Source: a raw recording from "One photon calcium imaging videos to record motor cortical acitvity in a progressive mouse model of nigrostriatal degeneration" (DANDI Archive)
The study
The authors image primary motor cortex (M1) repeatedly, at several ages, in MitoPark mice, which progressively lose nigrostriatal dopamine neurons, and in control mice, during a reach-to-grasp task. They ask how cortical activity and skilled movement relate to declining striatal dopamine.

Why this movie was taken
It is one of many recordings in that collection, not chosen for what it shows. Control mouse ncb2746, 14-week age point, freely moving; no reach times are given. Virally delivered CaMKII-GCaMP6f reports calcium in excitatory neurons (brighter when calcium rises); the cells are listed as layer 5 corticospinal. M1 is seen from the side through a prism GRIN lens with a head-mounted one-photon microscope at 20 Hz. Left: fluorescence with out-of-focus glow, fixed contrast; any vessels look dark. Right: same field, local dF/F (-0.4% black to +5.2% white), with 25 px blur subtracted and each pixel zeroed at its 25th percentile; field-wide changes are therefore removed, and motion or vessel-width changes can show at vessel edges. Seven raw frames are averaged per frame (about 0.35 s); 171 frames, 0 to 59.45 s, a short excerpt (raw frames 1465-2661 of 25068). No motion or bleaching correction. Scale not recorded; the view may be rotated or mirrored.

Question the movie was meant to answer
In a control mouse during a reach-to-grasp session, which M1 cells change their calcium signal, where, when and how often?

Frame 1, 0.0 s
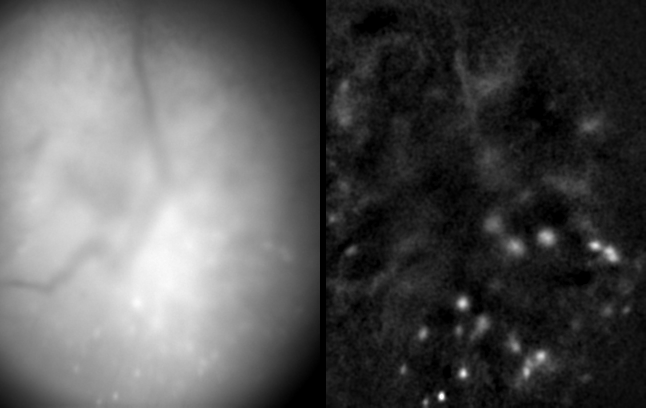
These are excitatory neurons of mouse motor cortex, listed as layer 5 corticospinal cells, whose axons carry cortical output to the spinal cord and help shape reaching and grasping. When such a cell fires, calcium enters through voltage-gated channels and GCaMP6f brightens. Calcium is then pumped out and the sensor dims over a few hundred milliseconds after a brief event, longer after a burst, so each 0.35 s frame reports recent firing rather than single spikes. This control mouse still has its dopamine input, and the recording asks which cells signal, when and how often, although no reach times are given to tie activity to movement.

At the start, a sparse subset already sits above its own low-calcium level. Three rounded, soft-edged sources near mid-field are probably somata slightly out of focus; a tight group lies toward one side, and about a dozen smaller sources cluster at one end, perhaps small or sharply focused somata or dendrites. Most of the tissue, including that around the two dark vessels, shows no discrete active cells, though silent or unlabelled neurons would look the same. One frame cannot separate rising from decaying calcium. The faint line along the long vessel is more likely motion or width change than firing.

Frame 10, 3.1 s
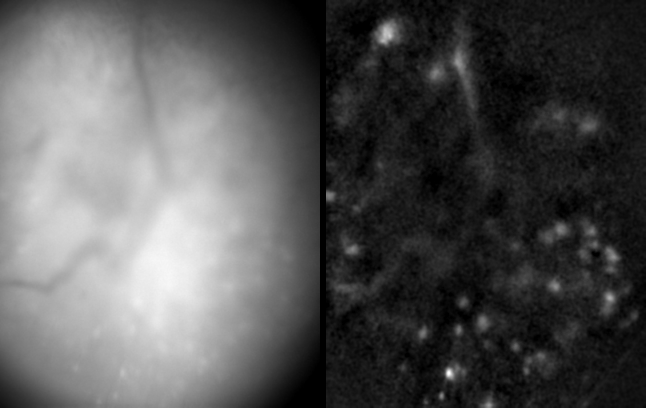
Activity passes from one set of corticospinal cells to another, and total fluorescence stays within about 1%, so there is no shared rise across the field. By 0.7 s a neighbour had lit beside the most isolated of the three mid-field somata, and more sources joined the side group. These stayed bright through about 1.4 s, then dimmed over the next one to two seconds. A cell at the far edge of the field, on the opposite side of the long vessel from the side group, burst with them, peaking at 1.4 s. Several sources near one end dimmed too, including one visible in the raw fluorescence. Decay this slow suggests bursts or continued firing before calcium was cleared, rather than single spikes.

As they faded, a large, soft-edged source at the opposite end, dark at the start, rose from about 2.1 s and was bright by 2.8 s, probably an out-of-focus soma. Small sources also appeared around the side group. Many persistent sources kept their positions, so gross movement does not explain the turnover. Different cells probably receive drive at different moments, but a link to reaching cannot be tested here. The brightening along both vessels comes with a slight sideways movement of the tissue, so it is probably motion rather than firing.

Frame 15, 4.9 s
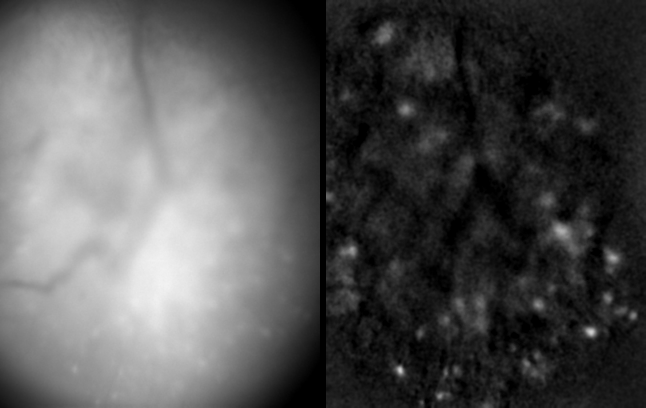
Corticospinal cells keep taking turns, and at least one source now appears to fire twice. In the side group, the brightest member dims by 4.2 s, then brightens again by 4.9 s with a diffuse halo, probably renewed firing, although neighbours blurred together could contribute. Nearby, one small source peaks around 3.5 s and fades as another rises from 4.2 s.

On the same side of the long vessel as the side group, an elongated cluster brightens by 3.5 s and fades over about a second after 3.8 s, consistent with a burst followed by calcium clearance. Beyond the long vessel, away from the side group, a compact source, probably a soma, climbs from 3.8 s and stays bright. The large soft-edged source at the far end declines only slowly, suggesting continued firing or a long burst's decay.

At 4.9 s the long vessel and branch-like bands beyond it abruptly darken while fine texture appears across the field. The tissue shifts slightly sideways in this frame and total fluorescence falls by about 1.5%, so brain motion explains this better than silenced neurons and makes faint changes in that frame unreliable.

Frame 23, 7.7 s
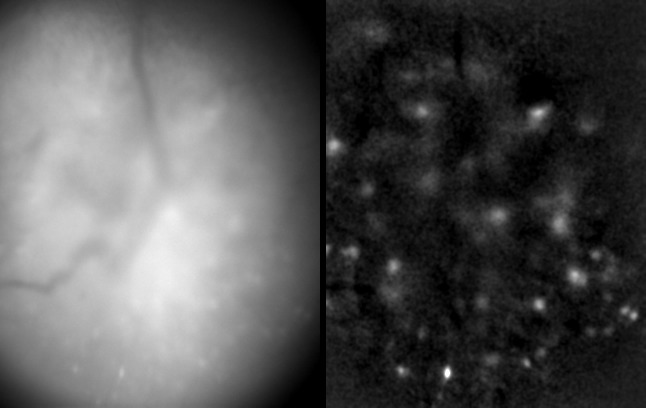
Firing in corticospinal cells keeps moving between neighbours, and several newly active cells stay bright for a second or more. In the side group, the brightest member fades as an adjoining elongated chain lights by 5.9 s, perhaps a dendrite or a row of blurred somata. A compact neighbour, probably a soma, rises with it and remains bright to 7.7 s, outlasting the chain, so it probably keeps firing. The original spot brightens again at 7.3-7.7 s, slightly displaced, so this may be the same cell or a neighbour. Beyond the long vessel, one soma-like source gives way to another beside it by 5.9 s.

By 7.3 s a new set joins: a source near the earlier elongated cluster, on the side-group side of the vessel, one at mid-field, and a small sharp one near one end, also visible in the raw fluorescence. Their close timing could reflect shared drive, or chance.

The dark vessel bands ease only partly by 7.7 s, because the sideways shift that began at 4.9 s is held and relaxes slowly; this is a sustained displacement of the brain rather than a single jolt.

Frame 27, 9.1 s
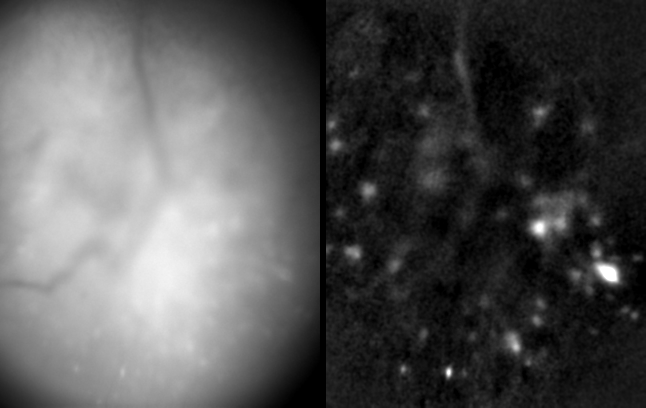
One corticospinal cell, or a tight pair, fires the strongest burst so far, while others begin around it. Within the side group, a source faint at 7.7 s rises by 8.0 s and reaches the display limit by 8.4-8.7 s. It is still there at 9.1 s and now stands about 6% above its surround in the raw fluorescence. Calcium climbing over several frames suggests sustained spiking rather than one brief event. The elongated shape could be a soma with its proximal dendrite, or two overlapping cells. The compact cell beside it fades meanwhile, so calcium does not rise together across the group.

Toward mid-field, a second soma-like source rises from 8.4-8.7 s within a diffuse glow, probably out-of-focus cells or processes, and a third brightens near the sharp-source end by 9.1 s. These staggered onsets suggest partly separate drive, while the earlier mid-field cell decays over about a second. The long vessel turns bright from 8.4 s as the tissue jumps sideways, opposite to its earlier displacement, so this is brain motion rather than firing. Several bursts starting beside such a jump could accompany a body movement, but that is a guess.

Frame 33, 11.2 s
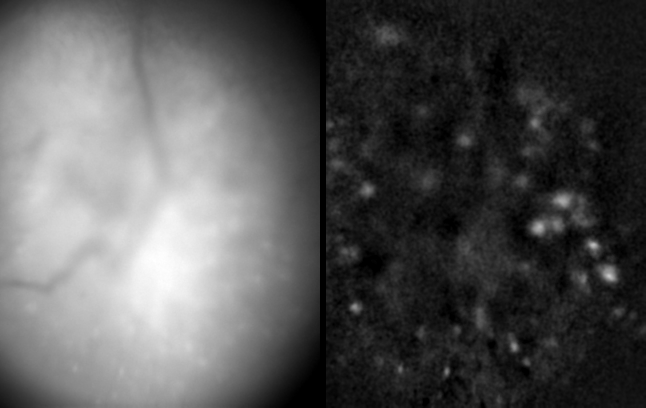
The strongest burst is ending, and firing passes to corticospinal neighbours beside it. The elongated source holds its peak through 9.4 s, then dims over nearly two seconds without going dark, so calcium clearance is probably slowed by some continued spiking. A compact neighbour, probably another soma, brightens from 9.4 s as it fades, peaks around 9.8-10.1 s and then declines gradually.

Toward mid-field, the second soma-like source loses calcium slowly while cells around it take turns: the adjoining chain peaks near 9.4 s, a row beside that soma strengthens at 10.5 s, and one spot in the chain stands out by 11.2 s. Near the long vessel's inner end, a rounded source rises from 9.4 s, peaks near 10.1 s and fades; its shape and timing differ from the vessel's, favouring a neuron.

The vessel switches between bright and dark within single frames after 10.1 s, favouring brain motion over width change. The diffuse mid-field glow and new sources at 11.2 s therefore need later frames to confirm them.

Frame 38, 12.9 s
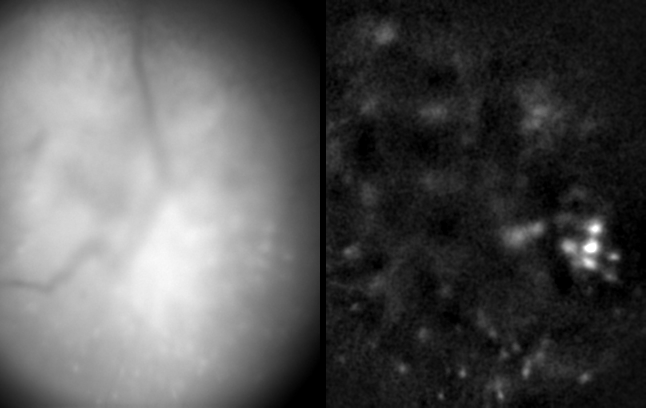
A compact set of corticospinal neighbours now fires together, the clearest coactivation in the side group so far. Beside two sources still bright from earlier activity, several soma-like neighbours begin rising at 11.9 s. They separate into distinct spots by 12.2-12.6 s, and the brightest reach the display limit by 12.9 s, also showing in the raw fluorescence. Calcium building over about a second suggests sustained spiking under shared drive, perhaps with local excitation, though overlapping processes could inflate the cell count. The dark rim around them comes from blur subtraction and is not evidence of inhibition.

Toward mid-field, the adjoining chain dims over about a second. The soma beside it persists more faintly, and a broad neighbour joins it by 12.9 s. The large soft-edged cell at the far end brightens at 11.5 s and then declines slowly, a second event after its rise near 2 s. The diffuse mid-field glow at 11.2 s has faded, so it was not sustained activity.

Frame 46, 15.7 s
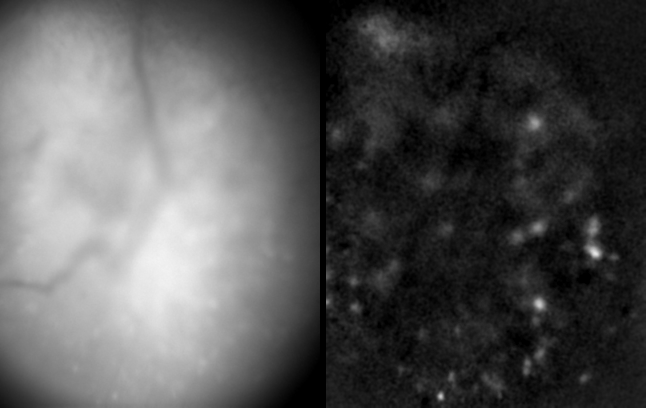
The coactive side group breaks up as its corticospinal members stop firing at different times, so if shared drive recruited them together at 12.9 s, it did not fix how long each fired. Several compact neighbours dim by 14.0 s, while two soma-like sources stay bright. The upper one then declines, and the lower is still the brightest at 15.7 s, suggesting continued spiking rather than calcium clearance alone.

Toward mid-field, the broad neighbour strengthens by 13.3 s, holds through 14.0 s, then fades over about a second and a half, leaving the adjoining soma slightly brighter. A smaller cell between this pair and the side group also peaks near 13.3 s, so the drive may have extended beyond the group.

Activity then appears elsewhere: one compact soma toward the sharp-source end rises from 14.3 s and stays bright, and another sharpens on the side-group side of the long vessel by 15.4-15.7 s. The far-end glow broadens from 14.3 s, perhaps several defocused cells, although motion could contribute.

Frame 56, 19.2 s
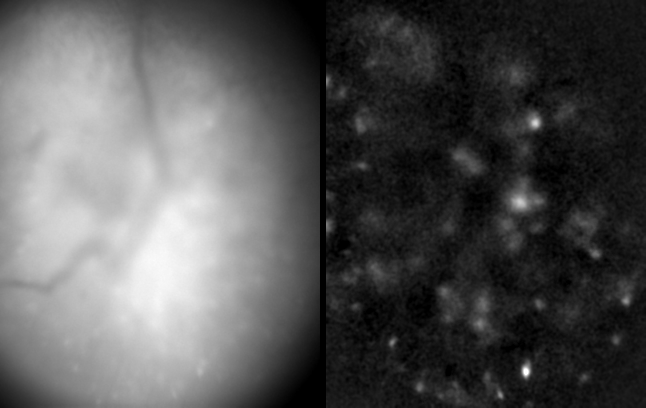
Firing shifts from the side group to corticospinal cells scattered across the field, with staggered onsets rather than one synchronous burst. The last bright side-group soma dims by 16.4 s, so its long calcium event is ending, although a diffuse cluster beside it brightens briefly near 18.2 s. The compact soma on the side-group side of the long vessel peaks near 16.4 s, dips at 17.5 s and is bright again by 18.9-19.2 s, probably two bursts.

Near the long vessel's inner end, a rounded source, probably a defocused soma, rises at 16.4 s and is bright by 16.8-17.5 s. It looks elongated by 18.2 s, perhaps because an adjoining cell joins, then fades. A broad mid-field neighbour follows, bright at 17.5 s, dimmer and two-lobed by 18.2-18.5 s, and bright again at 19.2 s, suggesting renewed firing or several overlapping cells. Beyond the long vessel, another source flares around 18.2-18.5 s.

Toward the sharp-source end, the persistent soma fades as a small, intense source climbs from 18.2 s, also visible in raw fluorescence, and two soft patches strengthen. Such broad recruitment could accompany a movement, but that is a guess.

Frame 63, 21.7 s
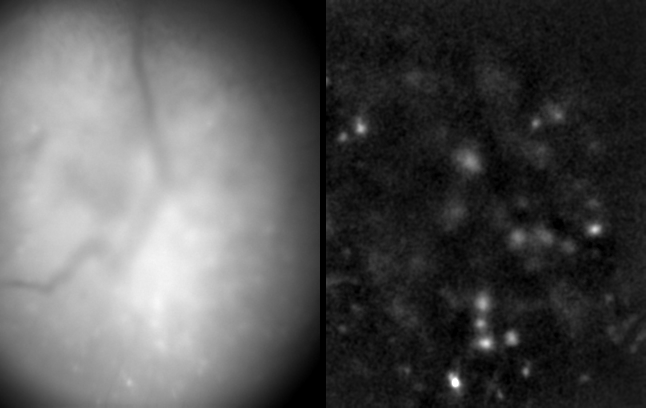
Corticospinal firing regroups into small local sets, and one cell may now show its dendrite. Toward the sharp-source end, the earlier intense source decays over about two seconds. Another nearby rises from 19.9 s and is near the display limit by 21.0 s, also visible in raw fluorescence. A thin line running from it at 19.9-21.3 s is probably its calcium-filled dendrite, though motion could sharpen such a line.

Just inward, two soma-like spots strengthen, a third in line with them brightens through 21.0 s, and one beside them joins at 21.3 s. This staggered recruitment fits shared drive or local excitation, but the aligned spots could also belong to one dendrite.

The broad mid-field source fades by 21.3 s as a smaller neighbour peaks near 20.3 s. Toward the side group, a compact soma bursts from 19.9 s and stays bright. Beyond the long vessel another peaks near 21.0 s, while the source at its inner end fades then brightens again by 21.7 s, probably repeat firing.

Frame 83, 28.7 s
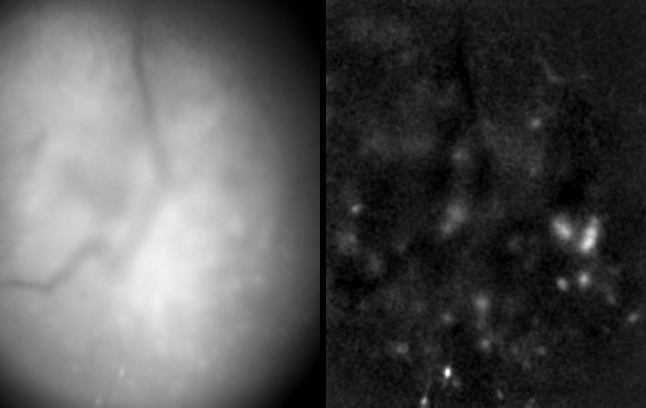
The side group of corticospinal cells fires together again after several seconds of scattered activity. Its compact bright soma fades by 24.1 s and only small neighbours flicker on near 25.2 s. Two sources then appear by about 27.3 s and are bright and elongated at 28.7 s, the outer one near the display limit. Recurrent joint firing fits shared drive returning to this set, although each source may be several blurred cells.

Just outside the group, one soma peaks at 22.7 s, dips at 24.1 s and is brighter at 25.2-26.2 s, probably two bursts; another joins beside it by 28.7 s.

The aligned spots now look more like separate cells than one dendrite: the lowest dims and brightens again by 25.2 s, while the middle one fades. At mid-field, activity passes along a row until 26.2 s. A broad source there builds to 25.2 s and persists, while a soma at the vessel's inner end fades to background by 25.9 s and one there bursts at 26.6 s.

At the sharp-source end, a neighbour takes over from the earlier cell. Dark vessel edges at 28.7 s suggest motion, so the fine lines there are uncertain.

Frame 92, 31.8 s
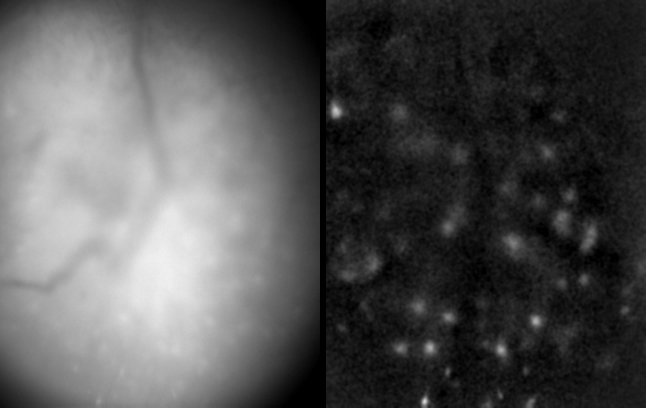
The joint side-group event breaks up, and corticospinal firing spreads to many separate cells. The group's inner source dims by 29.4 s while the outer one stays bright through 29.7 s and then decays over about two seconds, so any shared drive again did not set a common duration. Two soma-like neighbours just beyond them rise together from 29.7 s, hold through 30.8 s and fade, and the inner source partly recovers by 31.5-31.8 s. A nearby cell toward mid-field peaks weakly at 29.4 s, fades by 30.8 s and brightens again in the same place at 31.8 s, probably two separate bursts.

The broad mid-field source narrows to one compact soma by 30.8 s, suggesting that overlapping cells fell silent.

At the sharp-source end, one intense source fades as its outermost neighbour peaks at 29.7-30.1 s. A thin line running inward from that cell brightens with it, so it is probably a dendrite. About six compact somata just inward become bright between 30.1 and 31.5 s, in staggered order. Beyond the long vessel, an edge cell climbs from 30.8 s to a peak at 31.8 s. The curved signal beside the other vessel at 31.8 s could be neurons or motion.

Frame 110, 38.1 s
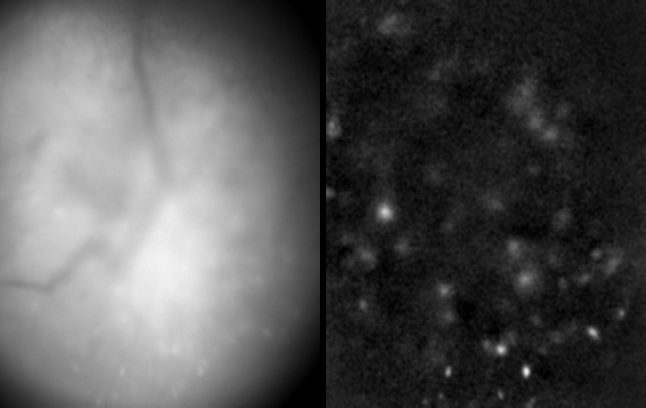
Corticospinal firing turns over almost completely, but some cells return, so separate bursts recur in the same neurons. The broad mid-field cell peaks at 32.2 s, falls to background by 35.0 s, then fires again at 36.0-37.1 s. As it dims, a neighbour brightens by 38.1 s. The side group fades by 33.9 s and recovers only weakly near 35-36 s. On the side-group side of the long vessel, an elongated pair flares at 34.3 s and fades within about a second and a half.

Toward the sharp-source end, the recent set of somata fades over about two seconds. One fires again from 36.0 s in the same place. Two small intense sources peak in turn, at 35.0-36.0 s and 37.1-38.1 s; the first had burst in the same place at 8.0, 24.5 and 29.0 s, the second at 18.9 s. Between here and the side group, a broad source rises first, then its small neighbour reaches the display limit and decays slowly, as after a sustained burst.

Beyond the long vessel, one soma brightens at 35.3 s, holds for about two seconds, then climbs further and shows in raw fluorescence at 38.1 s, while two spots in line with it fade, suggesting separate cells. A row across the vessel also strengthens, perhaps recruited together. The curved signal beside the other vessel is gone by 32.9 s, leaving its origin unresolved.

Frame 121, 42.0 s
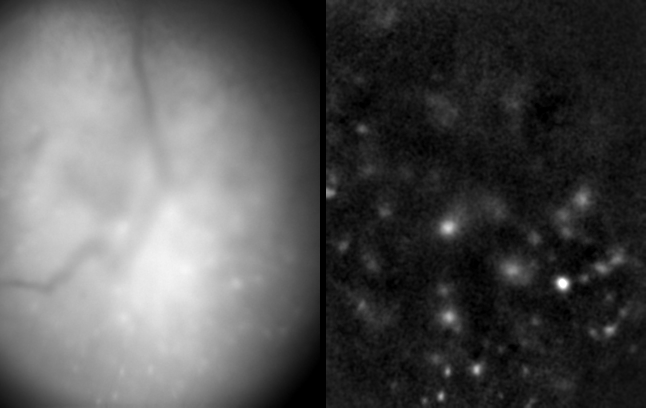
Corticospinal firing shifts to new cells while earlier bursts run down slowly. Beyond the long vessel, the bright soma holds to 38.8 s, then dims over about three seconds, which suggests that spiking tapers off rather than stopping at once. A smaller neighbour jumps to a peak at 39.2 s and fades sooner, so the two probably receive separate drive; it occupies the same place as the cell that burst near 20.6-21.0 s.

Toward the side group, one compact soma reaches the display limit by 40.6 s, dips slightly at 41.6 s and is back at the limit by 42.0 s, also visible in raw fluorescence. Renewed or continued spiking probably keeps its calcium high, and this is the soma that burst twice at 22.7 and 25.5 s. Its neighbours were active together at 38.8 s but faded before its burst.

Near the inner end of the other vessel, an elongated glow builds from 39.5 s, and a distinct soma stands out by 42.0 s. The glow may be out-of-focus cells or vessel movement, but the soma also shows in the raw signal.

At the sharp-source end, two small sources peak in turn, by 38.8-39.9 s and 39.9-40.6 s. A soma just inward strengthens to about 41 s with a short tail, possibly a dendrite.

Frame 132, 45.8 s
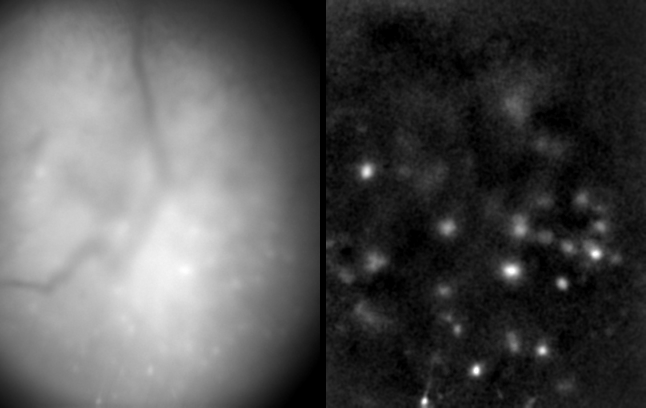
Corticospinal firing passes to new cells again, with side-group cells recruited stepwise rather than all at once. Two soma-like sources there brighten by 43.4 s, a third inward by 44.1 s, and others between and beside them by 45.1 and 45.8 s. This order suggests drive with different delays or thresholds, though blurred neighbours may overlap. The compact soma beside them holds its peak to about 43.4 s, then fades gradually, probably as its spiking tapers off.

At mid-field, one cell dims until about 44.8 s, then fires again and is near the display limit at 45.8 s, also visible in raw fluorescence. By the other vessel's inner end, the elongated glow disappears while the compact soma peaks near 44.1-44.4 s, supporting a neuron as its source.

Beyond the long vessel, a soma brightens at 43.0 s, dips at 43.8 s, then climbs to 45.8 s, probably a brief burst followed by a longer one. At the sharp-source end, one small cell stays bright from 43.4 s; another joins by 45.1-45.8 s with a thin line attached, probably its dendrite.

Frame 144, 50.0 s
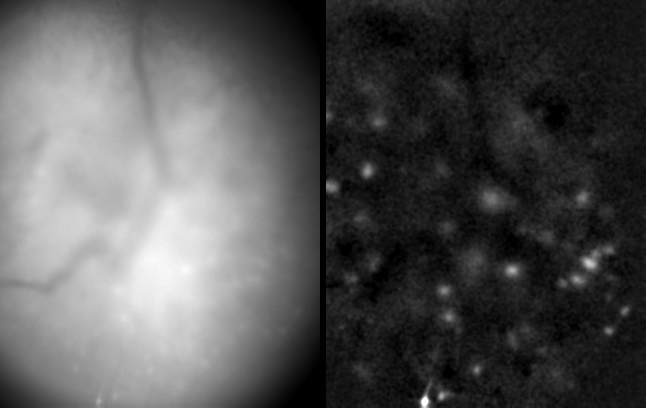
Corticospinal bursts overlap as one strong event runs down and neighbours become active in sequence. The mid-field cell stays at the display limit from 46.2 to 47.6 s, then dims over the following seconds without going dark by 50.0 s, suggesting that spiking tapers off while calcium is cleared. An elongated source beside it appears by 47.9 s and fades by 50.0 s; it could be a dendrite or a row of blurred somata. A rounded source at the long vessel's inner end builds from 49.3 s, probably a defocused neuron.

In the side group, the cells recruited earlier fade by about 48 s, and a slightly offset cluster strengthens from 48.6 s, brightest at 50.0 s. This again suggests that input shifts among neighbours rather than holding one fixed set active. Two small cells farther out also persist from about 47.9 s.

Beyond the long vessel, the bright soma holds for seconds before dimming. At the sharp-source end, the cell with the thin line stays intense and a neighbour joins from 48.6 s. The line stays visible throughout, strongest at 50.0 s with its cell at the display limit. It varies with the cell rather than with the vessel's movements, which fits a dendrite; in visual cortex, layer 5 apical trunks carry calcium signals closely coupled to the soma (PMC6974354).

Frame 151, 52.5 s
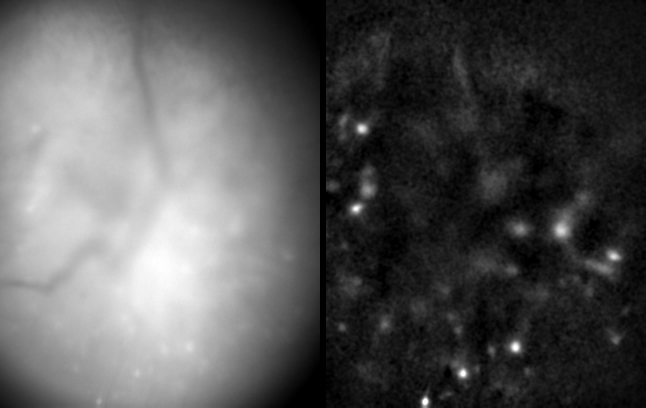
Corticospinal firing restarts in several new cells as the previous set runs down. The mid-field cell, the rounded source at the long vessel's inner end and most small sources dim by 51.1 s. Beyond the long vessel, one soma then climbs from faint to the display limit between 51.1 and 51.8 s and is already dimming by 52.5 s. Such a fast rise suggests a brief, intense burst; the same soma rose as abruptly near 20.6 and 39.2 s. Two cells nearby follow from 51.8-52.1 s, also visible in raw fluorescence, as an older neighbour fades.

Over the same second, a soma lights at mid-field, two intensify toward the sharp-source end, and an elongated glow beside the side group gives way to one bright soma. Their close timing could reflect shared drive, or chance. Total fluorescence also starts to rise, by about 1.5% from 51.4 to 52.5 s, which could be diffuse activity in processes and out-of-focus cells, but also focus or blood-volume change. The side group itself becomes streaked and weakens by 51.8 s, before one outer cell brightens at 52.5 s.

The thin line at the sharp-source end weakens after 50.4 s but is still attached to its bright cell at 52.5 s, which supports a dendrite.

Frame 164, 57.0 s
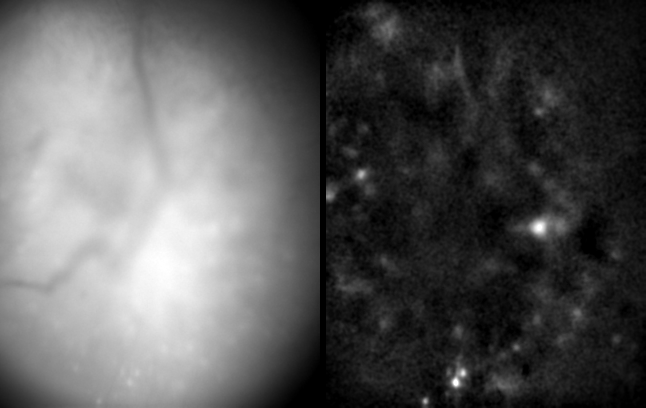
Corticospinal bursts started near 52 s run down, and firing restarts in a few cells by 57.0 s. Total fluorescence meanwhile climbs about another 1.5% by 55 s and stays high; this field-wide change could be diffuse activity in processes and out-of-focus cells, or a shift in focus or blood volume. Beyond the long vessel, two bright somata decay over about two seconds. One member of the pair between them peaks near 53.5 s, dims, then brightens again in the same place at 56.3 s, probably a second burst.

Around the vessel's inner end, broad glows peak in turn, on one side at 53.2 s and on the other by 53.9-54.6 s. These are probably defocused neurons, although the bright vessel edge follows a sideways shift of the tissue, so motion may contribute. A compact soma across the vessel is bright at 54.2-54.6 s and fades within about two seconds.

Toward the side group, two somata fade by 55.6 s. A diffuse glow then resolves into one intense soma between their positions at 57.0 s. It lies exactly where a soma burst near 9.1 s, so this cell has probably fired again. At the sharp-source end, one cell refires at 55.6 s, and immediate neighbours follow by 57.0 s, perhaps through shared drive.

